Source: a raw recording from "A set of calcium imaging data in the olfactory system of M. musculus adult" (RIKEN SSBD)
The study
Two-photon GCaMP imaging in living adult mice of sensory neurons, their axon terminals in glomeruli, and mitral/tufted cells, comparing activity during nasal airflow (natural breathing, artificial sniffing or continuous flow) and during odors at several dilutions.

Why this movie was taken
It is one trial of a series pairing 'Hex' (hexanoic acid or hexanal) or ethyl hexanoate, both 1:100, with periodic or continuous airflow. Here: 'Hex', periodic airflow, one artificial sniff per 0.6 s (inferred from labels and the series' signals). The signal is from mitral/tufted cells, inferred to be dendrites in glomeruli; GCaMP variant not recorded. Both panels show the same 509 x 24 µm strip, 0.66 µm per pixel, enlarged 3x. Top: gray fluorescence, lightly smoothed. Bottom: dF/F against the 47-52 s mean, 4 µm blur: black no change, red +30%, yellow +80%, white +150% or more, blue -25%, cyan -50%. 207 frames, 0.106 s apart, each averaging 3 scans, cover 47.0-68.8 s of a 76 s recording. Stimulus times are not recorded; odor onset near 54 s is inferred from sampled trials of the series. No motion or bleaching correction; detector offset not subtracted. The trial was not chosen for its content and may be uneventful.

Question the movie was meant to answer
Does fluorescence in the strip change with the sniff cycle or around the inferred odor time, and if so where, when and in which direction?

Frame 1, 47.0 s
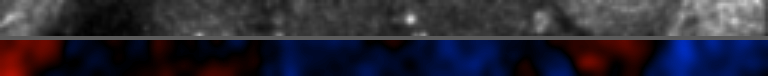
Mitral and tufted cells, the output neurons of the olfactory bulb, fill this strip with what are probably their dendritic tufts. Each tuft normally sits in one glomerulus, where axons of sensory neurons sharing a receptor release glutamate onto it. Calcium then enters the dendrite and GCaMP brightens, while periglomerular and other local interneurons restrain the response. Air alone can drive this circuit: in other work, many olfactory sensory neurons respond to airflow pressure as well as to odor, so each sniff can pace the glomeruli. The trial asks how 'Hex' alters activity under an imposed 0.6 s sniff rhythm.

At 47.0 s, about 7 s before the inferred odor onset, the dendrites appear to be in their airflow-driven or spontaneous state. Brighter neuropil at the two ends of the strip, separated by a dark gap and dimmer tissue, probably marks separate glomeruli, although resting brightness also reflects indicator expression and focus. Calcium is not uniform: one end and a patch just before the opposite end are modestly above their own pre-odor mean, while that opposite end and much of the middle are slightly below. Such differences would fit glomeruli at different sniff phases, but noise or slight tissue movement could also produce them, and one frame cannot show a rhythm.

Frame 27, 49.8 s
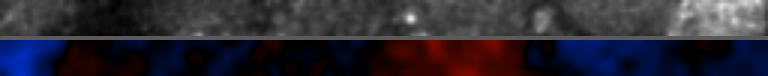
Still before the inferred odor, the tufts follow the imposed airflow, each glomerulus at its own phase. Calcium in the far end tuft peaks at 47.1, 47.6, 48.3, 48.9 and 49.4 s, once per 0.6 s sniff, swinging about 15% either side of its mean. The patch before the bright end rises and falls with it, more weakly. The bright end glomerulus swings most, about 20% each way, and lags the tuft by a little under 0.1 s. The central domain is weaker and later still: it dips at 49.3 s, while the far end tuft is already recovering, and is modestly raised now, when tuft and patch are low.

A rhythm repeated in every cycle, in several domains, is not noise; it fits sensory axons releasing glutamate with each sniff. Different receptor inputs and local inhibition could set the phases. Bright landmarks stay within a fraction of a micrometre, arguing against sideways movement, but small focus shifts could still contribute.

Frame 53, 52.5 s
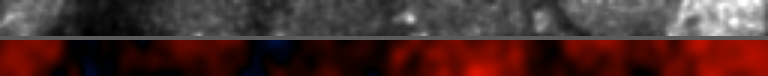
The glomeruli keep following the airflow, sniff after sniff and in a stable order. The far end tuft peaks at 50.1, 50.7, 51.2, 51.9 and 52.5 s with the patch beside it; the bright end follows slightly later and falls 20-25% below its mean between peaks. Calcium thus rises and clears within each 0.6 s cycle, probably because sensory axons release glutamate in bursts with each sniff, after which drive falls and inhibition acts.

The central domain lags the tuft by about 0.15 s and is irregular, its peaks ranging from a few percent to nearly 20% at the latest sniff. "The reverse" was therefore too strong: it lags rather than opposes its neighbours, and some cycles barely drive it. Landmarks stay put, and the mean of each domain over a whole sniff stays within about 5% of baseline, so nothing sustained precedes the inferred odor.

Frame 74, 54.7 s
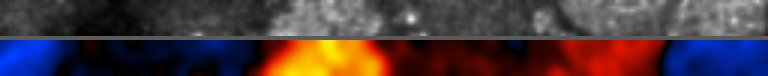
One glomerulus has abruptly switched on, most likely at the first effective sniff of 'Hex'. Its mitral and tufted dendrites stayed within a few percent of their pre-odor mean through 54.5 s, then reached about 10% at 54.6 s and 65% at 54.7 s, so nearly the whole rise takes 0.1 s. Dim neuropil becomes a sharply bounded domain 65-80 µm wide, close to the median mouse glomerulus, 78 µm [PMC12686850]. Sensory axons sharing a receptor for this odor probably released glutamate together, and shared excitation among the dendrites could amplify it. This domain had shown little airflow rhythm, so strong odor drive need not follow strong airflow drive.

The patch before the bright end rises with it to about 22%, roughly twice its airflow peaks, so it probably carries a weaker odor response as well. The bright end is about 15% low, at its usual trough, so its fall need not be odor-driven. The far end tuft is about 20% low, a little below its usual level at this phase; one frame cannot separate suppression from the rhythm. Landmarks hold position, so tissue shift cannot explain the main rise.

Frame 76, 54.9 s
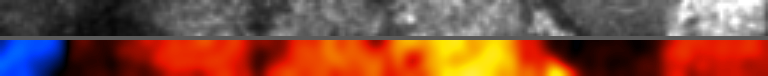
The odor response is spreading across glomeruli in sequence, probably because their receptor inputs reach threshold at different latencies within a sniff. The first responder holds for one frame, then falls from about 65% to 45% above its mean, as drive fades or inhibition arrives. Mitral and tufted dendrites in the adjacent central domain meanwhile climb from near baseline to about 75%, and those on its other side to about 35%. Dimmer gaps between domains and stable borders suggest separate activation rather than calcium spreading between glomeruli.

The bright end swings from below its mean to about 30% above, on time with the airflow rhythm but somewhat higher than its usual 20% peaks, so odor may add to it. The far end tuft had risen above its mean at this phase of every earlier sniff; now it stays about 25% low. That missing rise favors odor-linked suppression, though one cycle cannot prove it. The patch before the bright end has already returned near baseline, so its first odor response is short.

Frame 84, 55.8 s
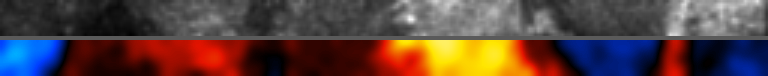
The odor response now runs with the sniffs, and the glomeruli peak at different times within each one. The first responder clears to below 10% by 55.3 s, jumps to about 50% at 55.4-55.5 s, and is nearly clear again at 55.8 s; the surges are about one sniff apart. The patch surges with it, to about 33%, then falls 10% below its mean, so its response is recurrent.

Central-domain dendrites peak near 100% at 55.2 s, dip to about 50% as the first responder peaks, and recover to 84% at 55.7 s. Tissue beyond the first responder follows this late timing at about 45%, then 37%. Since neighbours clear within 0.4 s, slow indicator decay alone is unlikely; later, longer glutamate drive or local excitation probably bridges the sniffs. A narrow band at the bright end's inner margin climbs to about 40%, while the bright end itself peaks near 20%, much as with air alone.

The far end tuft sinks to about a third below its mean with hardly any sniff swing. Inhibition between glomeruli or reduced sensory input could do this; in other work, suppressed mitral and tufted dendrites usually also received less glutamate [PMC8059884].

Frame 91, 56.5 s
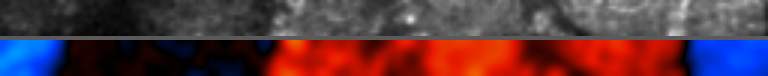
Mitral and tufted dendrites now repeat an odor sequence within each sniff, with each glomerulus keeping its own delay. The patch before the bright end and the first responder surge together at 56.0 s, about 0.6 s after their last surge, to roughly 43% and 65% above baseline. The bright end peaks at 56.1 s, at only about 17%, its inner margin reaches nearly 50% at 56.2 s, and the central domain recovers to about 70% at 56.3 s. At 56.5 s patch and first responder are both rising again, to about 25%, with the next sniff.

The central domain begins falling at 55.9 s, before the first responder rises, so that neighbour's inhibition is unlikely to start the dip; later sensory input or slower local circuitry fits better. It drops to about 35%, so it is strongly sniff-modulated as well as sustained.

Dendrites beyond the first responder still rise late in the sniff, but less each time, about 44%, 37%, then 19%, and are now at baseline; their drive is probably adapting or being inhibited. The far end tuft stays 28-34% low, with only a few percent of sniff swing, further supporting near-tonic odor-linked suppression.

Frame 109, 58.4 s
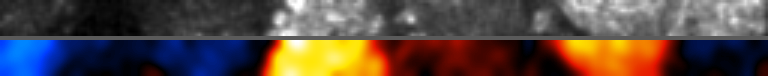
The odor response is redistributing among the glomeruli while staying tied to the sniff. Mitral and tufted dendrites in the first responder and the patch before the bright end surge together near 56.6, 57.2, 57.8 and 58.4 s, matching the 0.6 s rhythm. The patch's peaks grow, from about 45% to 50-55%, and it drains slightly below its mean each time. The first responder's neuropil repeats almost unchanged, at about 75-80%, draining to about 10% between surges. Growth there is confined to bright bodies at its margin, probably somata or thick dendrites: the stronger one now peaks near 130%, and both retain more calcium between surges. Rising firing or incomplete clearance could build this up.

The central domain peaks in the gaps, but its peaks shrink from about 60% to 25% and its troughs to about 10%, so its sustained component is fading, probably through adaptation or inhibition. Dendrites beyond the first responder no longer rise above their mean. The bright end's peaks halve to about 10%, yet it still falls 20-28% low, as if odor limits its airflow response. The far end tuft stays 30-36% low, its former 30% sniff swing cut to about 5%, so its suppression is persistent rather than a sniff-by-sniff dip.

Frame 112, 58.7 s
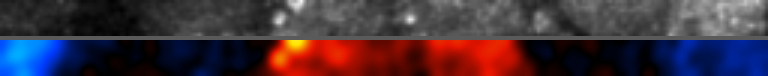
The glomeruli are entering the gap between sniffs, clearing calcium at similar rates from different heights. Dendrites in the patch before the bright end drop from about 50% to baseline in 0.3 s, and the first responder from 80% to about 25%. Each loses half its surge in roughly 0.2 s, so the patch looks emptier mainly because it peaked lower and slightly earlier; neither longer drive nor slower clearance is required in the first responder. The bright bodies at the first responder's margin, which may be somata or thick dendrites, remain at about 50-70%, but they started higher.

Central-domain dendrites climb from about 10% to 25%. They begin rising while the first responder is still near peak, so release from its inhibition alone is an unlikely trigger. The bright end peaks weakly, near 10%, at 58.6 s and is already about 12% low, so its sniff rhythm persists despite the odor. The far end tuft remains suppressed.

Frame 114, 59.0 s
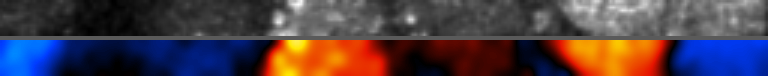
The next sniff has reached the odor-responsive glomeruli. Mitral and tufted dendrites in the patch before the bright end and the first responder surge together at 59.0 s, 0.6 s after their last surge. In about 0.1 s the patch jumps from 5% below its mean to about 50% above, close to its usual peak, while the first responder goes from about 10% to 43%, only half of its own. Such abrupt onsets suggest near-synchronous glutamate release, with drive reaching the patch a few hundredths of a second earlier. The patch fills a sharply bounded domain about 60 µm wide, probably its own glomerulus.

Central-domain dendrites fall from about 25% to 16% before the surge, then to 8%, again arguing that neighbour inhibition does not start their dip.

The bright end bottoms near 24% low, as deep as before odor; its peaks have shrunk while its troughs persist. The far end tuft stays suppressed.

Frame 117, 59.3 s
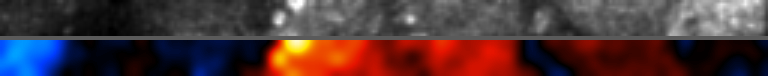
One sniff now plays out across the glomeruli as a sequence of peaks, set mainly by when drive reaches each. Mitral and tufted dendrites in the patch before the bright end reach about 50% by 59.0 s, hold for one frame, then drain to about 10% by 59.3 s. The first responder is still climbing at 59.1 s, to about 78%, and retains roughly 35%. It peaks after the patch and then falls at a similar pace, so a slightly later pulse of glutamate is enough; longer release or local excitation remains possible, but slower clearance is not needed.

The bright end recovers from about 20% low to just above baseline in 0.1 s, peaking at only about 9% at 59.2 s, one sniff after its last peak. That is consistent with a later airflow-driven input, with odor limiting its peak. Central-domain dendrites come last, climbing from about 8% to 25% and starting while the first responder is high. The far end tuft stays 31-34% low, lifting only a few percent with this sniff.

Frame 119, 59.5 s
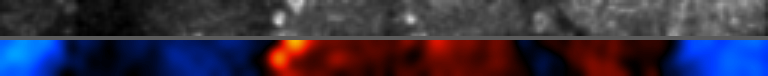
The glomeruli are emptying before the next sniff, while one may already be starting to respond to it. Mitral and tufted dendrites in the first responder fall from about 35% to 11%, as drive ends and calcium clears. The rounded bright body at its margin, probably a soma or thick dendrite, slips only from about 63% to 45%, whereas the brighter body beside it halves, from about 110% to 55%. Both end far above the neuropil. Calcium left over from earlier sniffs in thick compartments, which have less membrane per volume, would fit, though continued firing is also possible.

Central-domain dendrites hold near 25%, then drop to about 12% while the first responder is still falling, so that neighbour's surge again cannot cause the dip. This gap peak matches the one at 58.8 s, so their remaining drive has levelled off.

The patch empties at 59.4 s, then rises to about 9%, probably the next sniff's first input. The bright end sinks to 28% low at its usual phase, and the far end tuft stays suppressed.

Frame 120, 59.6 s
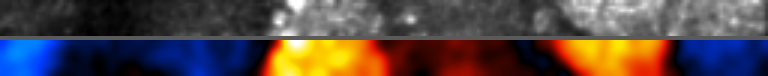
The next sniff drives both odor-responsive glomeruli together, 0.6 s after their last surge. Mitral and tufted dendrites in the first responder leap from about 11% to 66% above baseline within 0.1 s, and the patch before the bright end goes from about 9% to 59%. The patch's early rise at 59.5 s was therefore probably the first input of this sniff. Both domains fill within their old borders, which fits separate bursts of glutamate release onto each tuft.

The two bright bodies at the first responder's margin rise as fast as the neuropil: the rounded one from about 45% to 82%, its brighter neighbour from 55% to nearly 135%. Low membrane per volume should blunt such rises, so a thick compartment alone is not a full account; strong firing or a high calcium load on top of leftover calcium fits better.

Central-domain dendrites stay near 10%, at their usual trough. The bright end begins recovering, to about 12% low, while the far end tuft remains suppressed.

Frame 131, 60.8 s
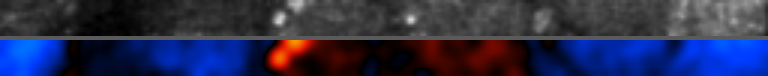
The sniff-locked cycle ran once more, then the next surge failed to appear. At 60.1 s the mitral and tufted dendrites of the patch had already risen from about 5% low to 30% above baseline, while the first responder was only at about 19%; at 60.2 s they reached about 59% and 76%. The patch leads by roughly 0.05 s, as in most recent surges, so the two differ in arrival of drive.

Central-domain dendrites peak in the gaps at about 30%, so their drive is not fading steadily.

By 60.8 s, slightly over 0.6 s after the patch's last onset, the patch should be rising again. Instead it is about 15% low, deeper than its recent troughs, and the first responder has emptied to a few percent, with only its marginal bright bodies at 40-50%. Odor drive may be ending, with inhibition lingering. A delayed sniff is less likely, because the bright end's trough and a small lift of the still suppressed far end tuft, from 36% to 27% low, arrive on time.

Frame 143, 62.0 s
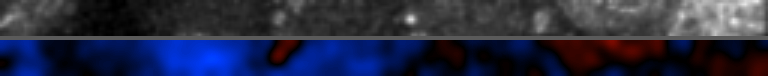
The odor drive has most likely ended while the sniffs continue. Mitral and tufted dendrites of the bright end peak at 61.0 and 61.5 s, on the 0.6 s rhythm, at about 8% and 13%. Yet the first responder misses successive surges and settles 10-13% below its mean, and the tissue beyond it is about 20% low. Lingering inhibition or post-firing hyperpolarization could hold them down; bleaching alone would not spare the bright end's peaks. The first responder's marginal bodies drain more slowly than its neuropil, from 40-50% to about 5-10%, and the central domain falls to near baseline with small rises of about 10% at 61.1 and 61.7 s.

The far end tuft lifts briefly to 16% low at 61.4 s and 10% low at 62.0 s, so its suppression is giving way to a sniff rhythm. The patch, 15-23% low and without its own sniff rhythm since 60.8 s, climbs to just above its mean at 62.0 s alongside it, resembling their pre-odor pairing and probably airflow-driven.

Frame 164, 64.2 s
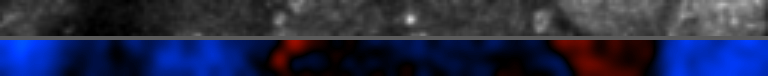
The circuit is returning to airflow-paced activity, but glomeruli recover unequally. Bright-end mitral and tufted dendrites swing with every sniff: troughs of 23-27% at 62.5, 63.1 and 63.7 s, and peaks growing from about 13% at 62.8 s to 18% at 64.0 s. This fits odor offset releasing airflow responses. The far end tuft swings again too, slightly ahead of it, reaching its mean at 63.3 and 63.9 s and sinking to about 24% low between.

The patch before the bright end swings about 20% from trough to peak, as before odor, but around a raised level: peaks reach 20-25% and troughs stay a few percent above its mean. Airflow pairing alone, my reading at 62.0 s, therefore does not explain its rise; rebound excitation after inhibition or prolonged excitatory drive probably adds a tonic component, though slight focus drift remains possible.

The first responder returns from about 13% low to near baseline without surging, so its suppression has lifted. Tissue beyond it remains about 15% low, while its marginal bodies stay 10-15% up, no longer draining.

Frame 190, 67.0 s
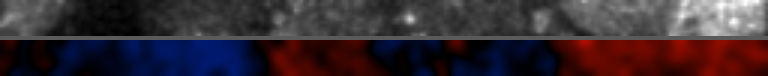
The circuit has largely settled back into airflow pacing, and the persistent odor-linked suppression of the far end tuft has lifted. Its mitral and tufted dendrites again swing about 30% with each sniff, peaks climbing from 6% at 64.5 s to about 17% at 66.3 s, with troughs near 18% low. The bright end peaks close behind it on every sniff, at about 15-20%, and falls 20-25% low between, as before odor.

The patch still reaches about 25% at 65.1 s but under 20% by 66.9 s, and its troughs now touch its mean at 66.1 and 66.6 s. The tonic component I inferred at 64.2 s is therefore draining, which fits fading rebound or excitation better than lasting focus drift.

The first responder now sits between its mean and about 10% above, with a small rhythm of its own: it rises at 65.3, 66.0 and 66.6 s, when both ends are falling, and sinks when the far end tuft peaks. This fits weak late-phase airflow drive, about 0.25 s behind the tuft; its raised level may be an odor aftereffect. Tissue beyond it stays 10-13% low, so recovery is incomplete or bleaching contributes there.

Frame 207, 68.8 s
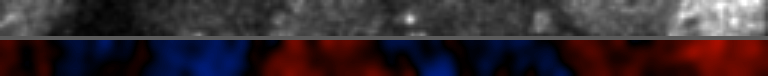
The glomeruli are back on the airflow rhythm, with no odor-sized surge left. Mitral and tufted dendrites of the bright end peak at 66.9, 67.6, 68.2 and 68.7 s, each one 0.6 s sniff apart and about 15-20% above their mean, and fall 21-23% low at 67.4, 67.9 and 68.5 s. The patch swings from about 5% low to 18% up, so most, but not all, of its excess has drained.

The far end tuft is already raised at 68.0 s while the bright end is still low, then both are up. It leads by nearly 0.1 s in each cycle, the order seen before odor. Most of the strip except the tissue beyond the first responder rises at 68.2 s, like the broad pre-odor rises.

The first responder varies between about 0 and 11% up, peaking at 67.1, 67.7 and 68.3 s, one sniff apart and after both ends, which supports the weak late-phase airflow drive suggested at 67.0 s. Its residual elevation, and the 5-12% deficit beyond it, could be odor aftereffects, though drift or bleaching could contribute.

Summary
Sensory axons sharing a receptor release glutamate onto mitral and tufted dendrites in a glomerulus; calcium enters and GCaMP brightens, while local interneurons limit the response. Before odor (47.0-54.5 s), dendrites swung with every 0.6 s sniff, each domain at its own phase: about 43% trough to peak in the bright end, 31% in the far end tuft, 20% in the patch, and weakly and later in the central domain. At 54.6-54.7 s the first responder rose to about 65%, nearly all within 0.1 s; the patch rose with it and the central domain followed, reaching 100% by 55.2 s. The far end tuft fell instead, staying about 25-36% low, its sniff swing cut to about 5%, until about 61.3 s. The first responder and patch surged on each of ten sniffs (54.7-60.2 s), the patch leading by about 0.05 s in most; both cleared equally fast. The central domain peaked about 0.2 s later and faded to 25-30%; tissue beyond the first responder faded within a few sniffs. From 60.8 s surges stopped while the airflow rhythm continued, most likely odor offset. The first responder and patch dipped below their means, then the patch rose above its own for several seconds. By 67.0-68.8 s, airflow swings dominated again, with small residual differences.

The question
Yes: fluorescence changes with both the sniff cycle and the inferred odor, in different directions by place. The movie answers this well for sniff locking: one 0.600 s rhythm holds its timing before and after the odor, most clearly in both ends and the patch. A trial of the same odor in a closely matching strip under continuous airflow nearly lacks the pre-odor rhythm, which supports airflow as its cause. The odor-time change is also clear: the first responder, patch and central domain rise from 54.7-54.9 s, while the far end tuft is held low (54.9, 59.0, 60.8 s). A second trial of the same pairing repeats these signs and sizes. Without stimulus times, absolute sniff phase, odor onset and offset remain inferred.

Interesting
1. The far end tuft loses fluorescence and most of its sniff swing throughout the odor response. It also falls, by about a quarter, in the continuous-airflow trial, so loss of airflow-timed bursts is not the whole cause. Interglomerular inhibition or reduced sensory input could do it; in other work, suppressed mitral and tufted dendrites usually also received less glutamate [PMC8059884]. I am sure of the decrease, not its cause. Image sensory terminals in the same glomerulus, then block local GABA and dopamine signaling.

2. Odor changes the sniff phase of some glomeruli and not others. The first responder moves from a faint swing about 0.2 s behind the far end tuft to strong surges roughly 0.2 s earlier, while the bright end keeps its phase and the central domain peaks about 0.2 s after the first responder. Receptor latency or local circuitry could let sniff phase carry odor identity. I am confident of the order, less so of the shift, because the airflow swing there is small. Record sniff timing, image faster, and vary concentration and sniff period.

3. After the surges stop, the patch stays about 20% low for a second, then sits about 15% high on average, with peaks of 20-25% (62.2-64.5 s). This could be inhibition followed by rebound, an odor-offset code. It recurs in the second 'Hex' trial, and is nearly absent with ethyl hexanoate, which barely drives the patch, so focus drift is unlikely. I am moderately sure of rebound. Repeat with recorded valve times and varied odor durations.

